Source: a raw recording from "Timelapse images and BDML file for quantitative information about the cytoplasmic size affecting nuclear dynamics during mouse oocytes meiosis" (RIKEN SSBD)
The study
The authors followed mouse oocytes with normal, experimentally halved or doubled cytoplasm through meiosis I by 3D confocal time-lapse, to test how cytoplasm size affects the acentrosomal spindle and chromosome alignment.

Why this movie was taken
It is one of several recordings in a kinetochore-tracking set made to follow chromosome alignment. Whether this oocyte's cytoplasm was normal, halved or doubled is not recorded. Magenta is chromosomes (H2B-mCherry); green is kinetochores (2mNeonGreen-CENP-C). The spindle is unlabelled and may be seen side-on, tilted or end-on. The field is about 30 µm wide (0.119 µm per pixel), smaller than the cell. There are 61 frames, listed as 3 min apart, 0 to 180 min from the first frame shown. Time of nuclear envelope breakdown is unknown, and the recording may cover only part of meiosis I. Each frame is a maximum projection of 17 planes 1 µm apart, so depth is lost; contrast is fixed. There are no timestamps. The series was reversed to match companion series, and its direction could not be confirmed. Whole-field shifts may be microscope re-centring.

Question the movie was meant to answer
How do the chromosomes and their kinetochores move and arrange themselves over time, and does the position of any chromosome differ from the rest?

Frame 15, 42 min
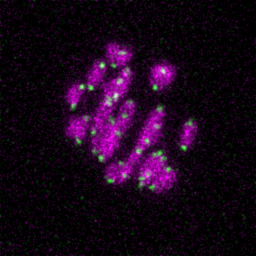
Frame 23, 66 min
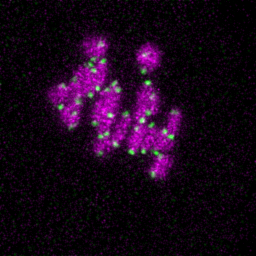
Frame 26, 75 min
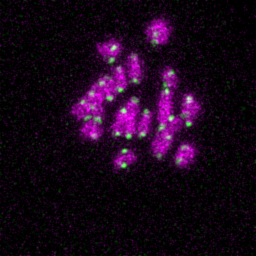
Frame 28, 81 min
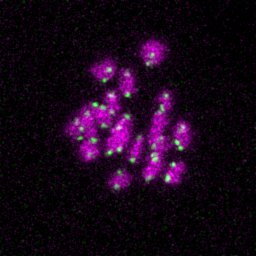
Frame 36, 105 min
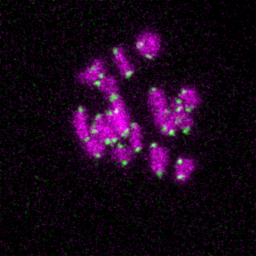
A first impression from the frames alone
The isolated bivalent stays on the same side along the homologue axis while that axis turns through a large angle. By eye on the contact sheets, the direction from the array centre to the rounded bivalent is about 50° at 42 min, 75° at 75 min, 80° at 105 min and 120° at 141 min. The shared homologue axis goes from about 60° to 125° over the same time, so the two stay within roughly 30°. The bivalent is therefore repeatedly displaced toward the same apparent pole. It is also strongly isolated at 42-45 and 141-144 min, when the belt looks most edge-on and rim projection should add least. At 156 min, when the belt opens, its distance falls. This favours a real, long-lasting axial offset over a belt-rim illusion. Against this, it is also isolated at 75 min with the belt open. A bivalent held off the equator for over 100 min without joining the group or reaching a pole would be an unusual stable intermediate position.

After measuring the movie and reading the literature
One chromosome pair stays off the spindle equator
In one mouse egg cell, a single chromosome pair stayed on the same side of the dividing chromosome group for about 100 minutes while the whole group turned together, most likely a late-aligning pair, although a flat image of a tilted, lopsided group is not ruled out.

In prometaphase I, mouse bivalents gather into a belt around the future equator and then stretch between the poles. The reader noticed one rounded bivalent staying outside this belt, on one side, while the homologue axis swings round, and argued that it is truly off the equator. The deciding test, its 3D position along the spindle axis, cannot be run: these are maximum projections and the spindle is unlabelled.

In projection the observation holds, for one bivalent in one oocyte. From 42 to 144 min its direction turns 53→120° while the axis turns 64→132° (mean mismatch 11°). Its axial offset is 6.5-9.7 µm and keeps its sign in 35 of 35 frames, with two independent axis estimates. Its centre lies beyond 98% of the other chromatin in 29 of 35 frames, or 26 of 35 with the kinetochore-based axis.

Several measurements weaken the argument. Isolation is not strongest at 42-45 min, and distance does not clearly fall at 156 min. Neighbours on both sides turn as well (39° and 18°, against 43° over the longer interval for this bivalent), so the array turns largely as a body and anything in it would keep its side. Tilted symmetric or bowl-shaped belts rarely imitate the offset (at most 1.5% of draws), but a tilted lopsided belt does so in 25-56%. Against that, around 132-144 min the other chromatin is nearly symmetric, about 5 µm either way, while the bivalent sits at 8.4-9.0 µm. I put real axial misalignment at about 60% and projection of a lopsided belt at about 33%.

The bivalent is the largest isolated one, and its kinetochore midpoint sits on the array side of its chromatin in 44 of 44 frames, by 0.6 µm against 0.1 µm for others. Outliers in one sister movie show the same in 4 of 4 sampled frames, in another in 2 of 3. A one-sided pull would do this, but so could tilt or chromosome shape; attachment is untested.

The state ends. After 144 min the deviation grows, axial offset drops to 3.6 µm and lateral offset rises to about 8 µm by 180 min, and the bivalent touches the belt. If the inferred time order is right, this is delayed congression. Outliers that return to the group appear in 2 of 3 sister movies.

The set was chosen to track misaligned chromosomes. The likely source paper, Kyogoku & Kitajima 2017, could not be read. Misaligned bivalents in mouse meiosis I are known (nearest opened PMC3898714). This is one more measured example.

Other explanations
1. Projection of a tilted, lopsided belt with the bivalent near the true equator, about 33%. FOR: maximum projection loses depth; simulated lopsided belts reach the observed z in 25-56% of draws; the array co-rotates; the bivalent ends as a lateral rim member; the rest is slightly skewed to its side (98th minus opposite percentile, median +1.2 µm). AGAINST: at 132-144 min the rest is nearly symmetric about its centre; symmetric and bowl-shaped belts fail (at most 1.5%); a 60° tilt should halve all homologue lengths, yet long stretched bivalents are seen at f45 (by eye).
2. A stable off-equator holding position with one-sided kinetochore pull, about 5%. FOR: long duration, 44/44 array-side kinetochore midpoint. AGAINST: it moves back toward the belt by 180 min; tilt or chromosome shape can give the same; no attachment data.
3. Tracking, drift, saturation or duplicate-frame artefact, about 2%: positions are relative to the array and the object is plainly visible.

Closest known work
Nearest opened: PMC3898714 (passages opened): says meiosis I is unaffected by rare achiasmatic or misaligned bivalents and that the checkpoint response to a few misaligned chromosomes is weak. Same: misaligned bivalents in mouse oocytes are known. Differs: no single-bivalent axial track. What is left as new is only the track of this one bivalent and its array-side kinetochores.
PMC12457643 (passages opened): chromosomes move along the spindle surface to the prometaphase belt, then stretch and align; misaligned chromosomes increase with reduced Kif11; stretching fails in the outer equator. Differs: Kif11 dosage defect, population scores.
PMC7253481 (passages opened): Prc1 depletion delays bipolarization and increases misaligned chromosomes. Different cause.
PMC3220673 (passages opened): one bivalent can keep the checkpoint active; no position tracking.
PMC6063951 (passage opened): bivalents with asymmetric kinetochores reorient; not an off-equator position.
PMC4507009 (abstract only): live single-chromosome tracking in aged mouse oocytes; univalents precede most errors. Here the bivalent looks intact.

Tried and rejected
An automatic nearest-blob tracker failed from f17 and was discarded. Late positions at f58 and f60 in checks were off target and were corrected in a check. The elongated-blob axis was too noisy (often 1-3 blobs). The first simulation used only symmetric belts; adding lopsided belts removed its force and lowered the main probability. The reader's 'edge-on when most isolated' and 'distance falls at 156 min' arguments were not upheld. Kinetochore separation does not discriminate: 1.71 µm against 1.83 µm for other axially outer bivalents. My earlier wording that both kinetochore groups face the equator was too strong: one is near the centre or slightly outward.

